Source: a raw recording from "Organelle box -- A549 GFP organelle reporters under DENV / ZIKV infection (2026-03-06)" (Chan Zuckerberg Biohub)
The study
Live A549 human lung adenocarcinoma cells, each well carrying one GFP-tagged organelle marker, were imaged in 3D every 6 h on a spinning-disk confocal under four conditions: two uninfected replicate wells, Dengue virus and Zika virus.

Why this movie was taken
It is one field of a systematic collection made to record organelle reporters and cell appearance with and without virus; it was not chosen for what it shows. This is a field of well D5, to which Zika virus was added. Left panel: GFP-tagged ATP1B3, a plasma-membrane marker, as the archive's maximum projection, which may not span the whole cell depth (gamma 0.7, fixed contrast; the brightest parts can saturate). Right panel: label-free phase of the same field, one plane, reconstructed from brightfield. No channel reports which cells are infected. Four frames, at 0, 6, 12 and 18 h after the first; filming began a few hours after virus was added, exact delay and dose not given. 0.353 µm per pixel. Cells can move, divide or detach unseen between frames. Bleaching, drift and focus are uncorrected. Dengue and uninfected wells were filmed the same way for comparison.

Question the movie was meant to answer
Do the ATP1B3 signal and the cells' shape, number and arrangement change over 18 h in a Zika-virus-treated well, and if so, how?

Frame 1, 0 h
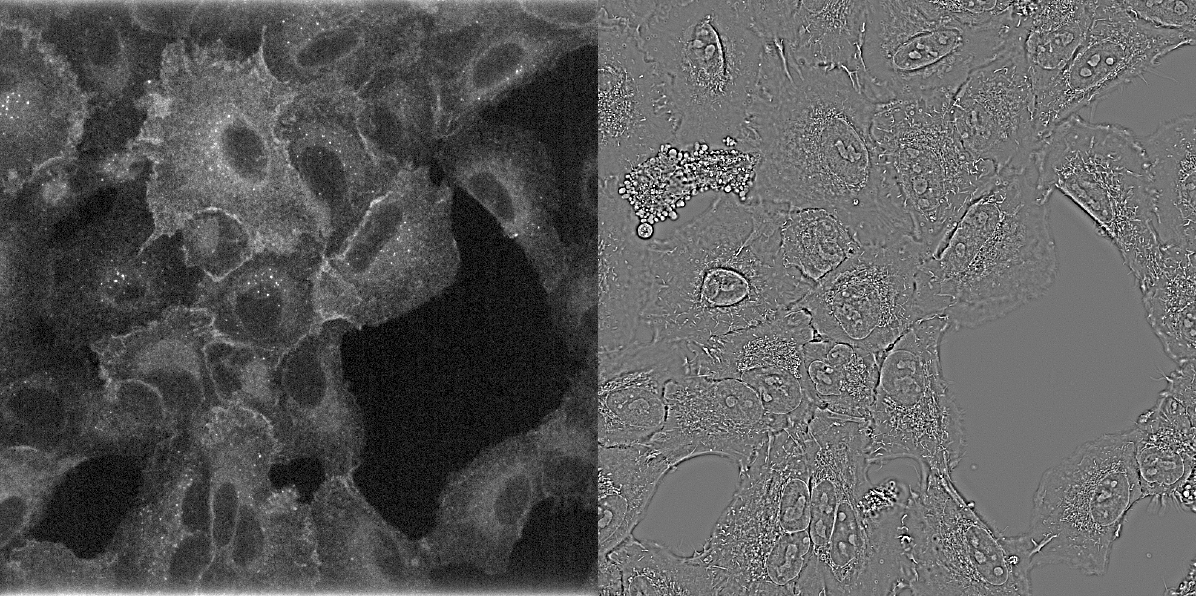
These A549 lung epithelial cells are still well spread and attached, joined in an incomplete sheet with cell-free gaps. ATP1B3 is the β3 subunit of the Na⁺/K⁺-ATPase. Such β subunits pair with the catalytic α subunit in the ER and help it reach the surface, where the pump maintains the ion gradients behind membrane potential and cell volume. Here ATP1B3 covers the cell surfaces and strengthens along contacts and ruffled margins, probably where membranes overlap, fold or stand upright. It leaves nuclei dark, while puncta near several nuclei are probably endosomes, lysosomes or Golgi-derived carriers. Signal differs between neighbours, which could reflect expression, cell thickness or the depth projected.

Phase shows flat cells with granular cytoplasm, intact nuclei and clear nucleoli, and thin lamellae bordering the gaps. One elongated body, nearly 50 µm long and fringed with refractile blebs, holds two separate patches of moderate ATP1B3. It could be one or two living cells that are blebbing, perhaps around division, or dying cells; one frame cannot say. A smaller refractile cluster lower in the sheet may be debris. A few hours after virus addition, neither can be attributed to Zika, and similar bleb-covered cells occur in uninfected wells.

Zika replicates on remodelled ER membranes, and in other studies can cause vacuolation and death in A549 cells, usually over a day or more. The experiment asks whether pump distribution, cell shape and number change over that approach. Nothing here identifies infected cells.

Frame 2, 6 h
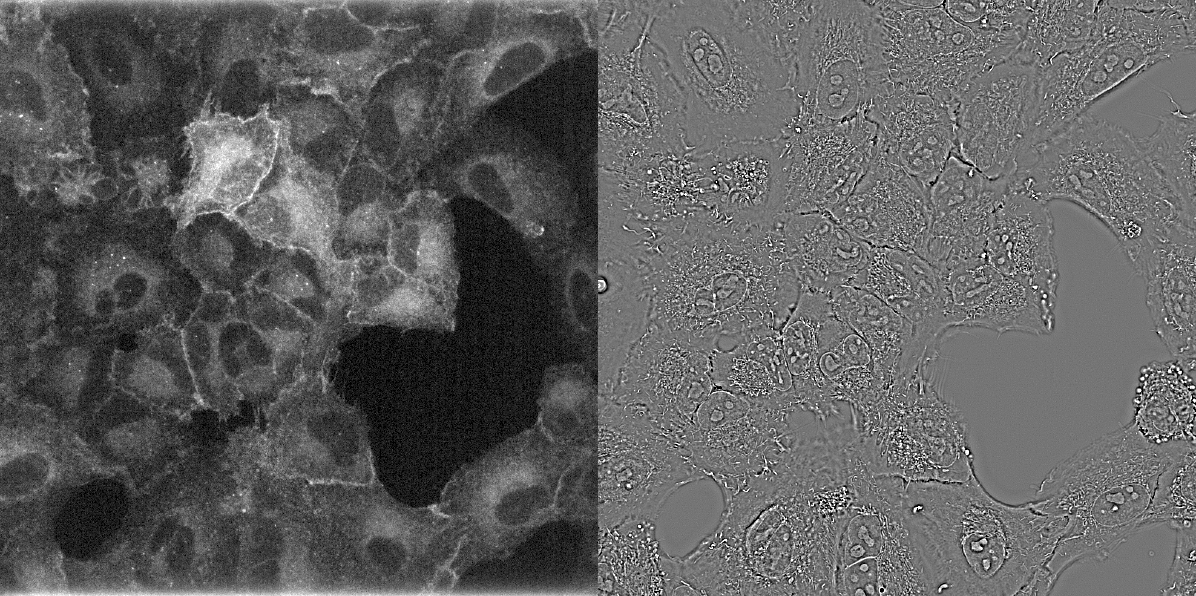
The sheet is still growing and rearranging rather than collapsing. The broad, ATP1B3-rich cell has given way to two smaller bright neighbours sharing a sharp border, and the single-nucleus cell at the large gap's edge to two cells with a contact between them. Both changes probably reflect division, though no mitosis was caught and migration could contribute. Neighbouring cells are also smaller and more crowded, while spreading cells have narrowed the lower-left gap from about 490 to 190 µm².

ATP1B3 now outlines more contacts and is stronger beside several nuclei. Compact cells stack more membrane into a projection, so this need not mean more pump; a larger ER–Golgi pool is another possibility. Perinuclear puncta are less obvious, perhaps through altered trafficking or depth.

The bleb-fringed body has lost most of its blebs and become two granular bodies, with beaded strands between them and radiating ATP1B3-positive folds. That looks more like a pair of cells separating and respreading than like debris, though debris taken up by neighbours is possible. At the field's edge, a compact cell is studded with surface blebs but keeps a nucleus with nucleoli. Blebbing of this kind also occurs in uninfected wells, so it is a sign neither of death nor of Zika on its own.

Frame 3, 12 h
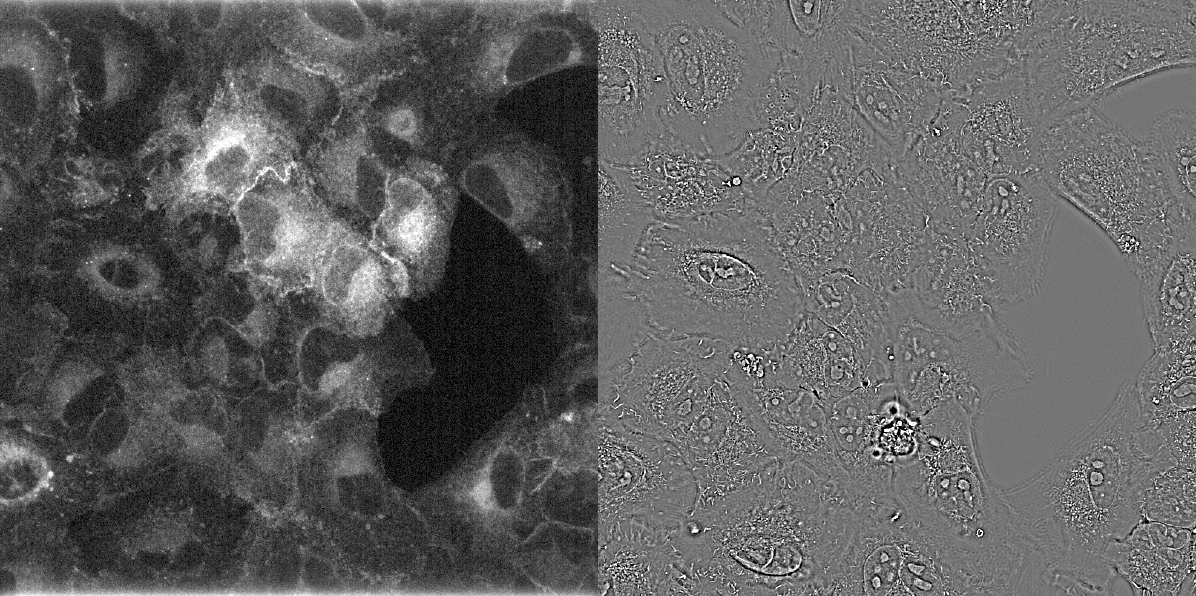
The cells keep spreading into free space while more of their visible ATP1B3 sits inside. The lower-left gap has closed, and thin lamellae have advanced into the large one, so motility and adhesion largely persist. In the brightest cells, ATP1B3 now concentrates beside the nucleus; two gap-edge cells show a nuclear-envelope rim, and a cell at the field's edge has a bright ring round its nucleus. Because that envelope is continuous with the ER, where β subunits are made, the pattern suggests a larger ER–Golgi pool, from high reporter expression or slower export. Five pools exceed about 55 µm², against none, none and three in three uninfected fields at this time. Zika-driven ER remodelling could contribute, but a shifted focal depth could also reveal nuclear rims while weakening contact outlines.

The surface pool remains: bright, folded contacts still join the ATP1B3-rich neighbours, probably where membranes overlap or are under less tension.

A refractile, blebbed body, smaller than a spread cell, now lies in or on the lower sheet and is probably a dying cell or its remains. Where the blebbing cell stood at the field's edge, spread granular cells with an intact nucleus now lie, so it may have flattened again, though it was not tracked. Most nuclei look intact, so there is no widespread death.

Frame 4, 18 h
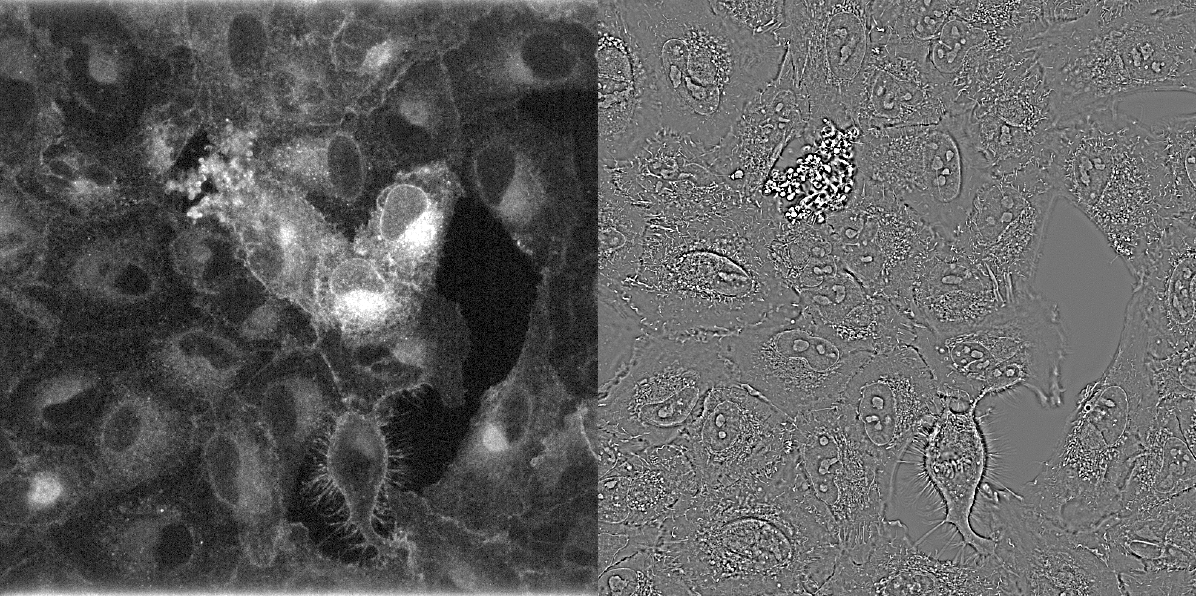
A cell at the gap's lower edge is in mitosis while one ATP1B3-rich cell is probably dying, and the rest of the sheet holds together. The mitotic cell has narrowed into a spindle shape, and its nuclear outline and nucleoli are gone. A row of short condensed chromosomes, about 13 µm wide, lies across its long axis, as in late prometaphase or metaphase. Its ATP1B3-positive surface has drawn back from the substrate, leaving retraction fibres, membrane tethers still anchored at old adhesions. In other cells CDK1–cyclin B1 dismantles focal adhesions at mitotic entry, causing this rounding and forming these fibres (PMC9106588); a dividing cell in an uninfected well here does the same.

Where the upper bright neighbour lay, a cluster of refractile, ATP1B3-coated vesicles now sits beside bare substrate, with no nucleus visible and the bright shared border lost. Apoptosis is likely but unproven, because living A549 cells can also bleb heavily. Elsewhere, lamellae still narrow the gaps, and most nuclei look intact.

In the two bright gap-edge cells, juxtanuclear ATP1B3 has intensified and nuclear rims have sharpened, strengthening the case for ER–Golgi accumulation. Compact pools now also stand beside nuclei in dimmer cells. Six exceed about 55 µm², against none, none and one in three uninfected fields at 18 h. That fits Zika-altered ER, but well differences and reporter overexpression remain possible, and no cell is known to be infected.

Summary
A549 cells build a motile epithelial sheet. In it, ATP1B3 helps the Na⁺/K⁺-ATPase leave the ER and reach the surface, where the pump maintains ion gradients and cell volume. At 0 h, ATP1B3 covered spread cells and marked contacts and ruffles, and a bleb-fringed body lay in the sheet. By 6 h, that body had become two granular, probably respreading cells; broad cells had given way to smaller, crowded neighbours, probably through unseen divisions, and contacts were sharply outlined. By 12 h, lamellae had closed one gap and narrowed another. Visible ATP1B3 had shifted toward juxtanuclear pools, with nuclear rims suggesting ER retention or increased synthesis. A small blebbed body in the lower sheet suggested a death.

By 18 h, these pools had brightened, notably in two gap-edge cells. One ATP1B3-rich cell had probably died, leaving coated vesicles, while a cell at the gap's edge was in mitosis, its chromosomes aligned and its surface drawn back onto retraction fibres. Most other cells stayed spread, with intact nuclei. The sheet therefore kept moving and dividing while one or two cells failed and pump-subunit trafficking apparently changed.

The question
Yes for change; not settled for cause. ATP1B3 goes from mainly surface and contact signal at 0 h to prominent juxtanuclear pools in several cells at 12–18 h. Compact pools above about 55 µm² number 0, 2, 5 and 6 at the four times. Two other fields of this Zika well have seven each at 12 h and four or five at 18 h; three fields from two uninfected wells have 0–3 at 12 h and 0–1 at 18 h, though one had three at 0 h. Focus alone is an unlikely explanation, because phase sharpness dips at 12 h and rises at 18 h while the pools persist, and uninfected wells also sharpen at 18 h without gaining them. Still, all Zika fields come from one well, reporter levels vary, and infected cells are unidentified.

Cell shape and arrangement change as in a growing sheet: cells crowd by 6 h, and the large gap shrinks by roughly two-thirds, from about 4,400 µm². Visible nuclei rise from about 32 to 39 by eye, so no net loss is evident. Gaps also shrink in uninfected fields. Probable deaths are local, a blebbed body at 12 h and a fragmented cell at 18 h, and no general rounding or detachment appears.

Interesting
1. Juxtanuclear ATP1B3 also appears in dimmer cells by 18 h, some with displaced or indented nuclei. In HeLa cells, Zika gathers ER into perinuclear replication compartments of 50–300 µm² (PMC10754076), similar in size to the larger pools here. In alveolar epithelial cells, stress can retain pump β subunits in the ER (PMC7073107). Golgi accumulation or overexpression could look similar. The accumulation is fairly certain, a viral cause plausible but unproven. Stain for Zika envelope or NS3, calnexin and GM130, across replicate wells.

2. Heavy blebbing need not mean death here. The 0 h body probably became two cells, and bleb-covered cells also occur in uninfected wells; the 18 h cluster, with no visible nucleus and bare substrate beside it, is the better candidate for death. Confidence is moderate. Frequent imaging with annexin V and a membrane-permeability dye would test it.

3. The mitotic cell at 18 h lines up its chromosomes across its long axis while still elongated and tethered by retraction fibres, so it will probably divide along that axis. Division so late suggests that this cell, infected or not, was not arrested before mitosis; whether it completes division is unseen. Imaging every few minutes with a chromatin marker and a viral stain afterwards would show whether infected cells divide normally.

